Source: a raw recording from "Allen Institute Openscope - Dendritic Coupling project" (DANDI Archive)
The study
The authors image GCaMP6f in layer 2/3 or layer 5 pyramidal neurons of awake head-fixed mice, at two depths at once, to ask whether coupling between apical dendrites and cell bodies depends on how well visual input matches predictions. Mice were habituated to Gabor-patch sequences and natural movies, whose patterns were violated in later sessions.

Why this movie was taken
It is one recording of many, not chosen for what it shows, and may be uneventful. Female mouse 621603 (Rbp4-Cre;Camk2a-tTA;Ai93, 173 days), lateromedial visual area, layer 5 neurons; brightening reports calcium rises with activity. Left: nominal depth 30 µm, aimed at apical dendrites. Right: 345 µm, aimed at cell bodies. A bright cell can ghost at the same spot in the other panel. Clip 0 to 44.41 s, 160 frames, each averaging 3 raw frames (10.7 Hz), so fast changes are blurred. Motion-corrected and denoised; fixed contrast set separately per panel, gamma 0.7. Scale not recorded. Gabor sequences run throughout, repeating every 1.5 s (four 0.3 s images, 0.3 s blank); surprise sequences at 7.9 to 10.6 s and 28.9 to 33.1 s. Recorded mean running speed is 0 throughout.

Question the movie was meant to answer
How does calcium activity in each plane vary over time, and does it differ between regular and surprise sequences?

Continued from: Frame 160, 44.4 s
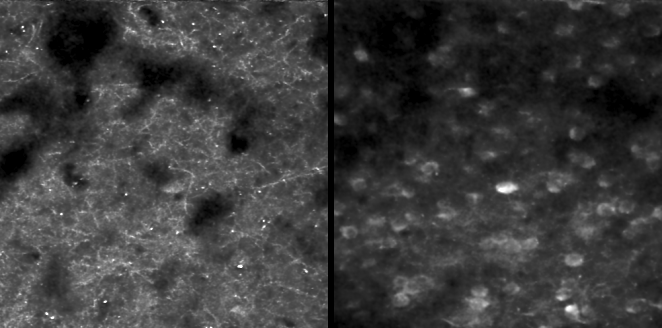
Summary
Layer 5 pyramidal neurons integrate inputs near the soma with inputs to a superficial apical tuft. Spikes and dendritic calcium events admit calcium, which GCaMP6f reports until it is cleared. Here activity was sparse and passed between individual cells, with most bursts rising within a few tenths of a second and fading over about one to two seconds. One soma burst at 4.5 s and the flattened soma at 5.6 s; the flattened cell rose again at 11.2, 13.7, 18.7 and 41.1 s, with tails lasting many seconds. During the first surprise, two somata and a straight tuft dendrite brightened by 8.4 s, and a ring-shaped soma flared at 10.6 s. A soma near the field's edge burst at 10.3 and, more strongly, at 12.0 s. The cell with the curved process was active near 4, 13.1 and 22.1 s, all under regular sequences. The filled central cell rose slightly at 7.0 to 7.5 s and clearly at 27.4 to 28.2 s, each time before a surprise. The ring-shaped soma rose modestly near 30 s and strongly at 33.0 to 33.5 s. Three tuft segments flashed together at 3.6 to 3.9 s and five at 35.8 s. Many somatic bursts had no visible tuft partner.

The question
The movie answers the first part fairly well and the second only partly. Deep activity varied as brief, mostly asynchronous bursts in single somata (4.5, 5.6, 12.0, 13.1, 20.7, 22.1, 26.0 and 41.1 s). Most tuft branches changed little, apart from single-branch flashes (8.4, 9.2, 11.2, 16.5, 28.5 and 30.7 s) and the coordinated events at 3.9 and 35.8 s. Counted across 55 active deep sites, calcium rises came at about 2.8 per second around surprise and 2.1 per second otherwise, within the spread expected if the surprise times were shifted. The first surprise was busier and the second quieter than average, so there is no consistent population change; tuft sites gave the same answer. One ring-shaped soma is a possible exception: its late-sequence rises were largest in three of the five surprise sequences and smaller in all 24 regular ones tested. It was picked out after the fact from many cells, so this is a lead, not a result. Soma-to-tuft coupling cannot be judged without traced dendrites.

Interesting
1. The ring-shaped soma flared at 10.6 and 33.0 s and rose modestly near 30 s, each time around the last image of a surprise sequence, the image changed in an earlier dataset of this design (PMC10860604). It could prefer the changed image's features, signal the violation itself, or have fired by chance. My confidence in a true surprise response is low. Aligning its trace to all sequences of the session, and showing the same changed images as expected ones, would separate these.

2. Three tuft segments at 3.9 s and five at 35.8 s brightened with matched time courses, the second above a deep soma that doubled its signal. In primary visual cortex, tuft events of one layer 5 neuron are nearly always shared between branches and seen in the soma, while about 40% of somatic events fail to reach the tuft (PMC6974354). One tuft per event is therefore likely; my confidence in the synchrony is high, in that particular parent low, because its larger burst at 2.2 s left those segments dark. A volume stack tracing trunks, or sparse labelling, would identify the parent.

3. The curved-process cell and the flattened cell fired repeatedly under regular sequences, and the touching ring-shaped soma fired at other times. The flattened cell stayed above rest for seconds after its bursts. Private inputs, higher excitability or slow calcium clearance could explain this; I am fairly confident of the recurrence, less so of the cause. Targeted electrical recording during imaging would tell lasting spikes from lasting calcium. The filled central cell also deserves this: it lacks a dark nucleus, yet its rises recover about as fast as its neighbours', so nuclear indicator is plausible but not shown.

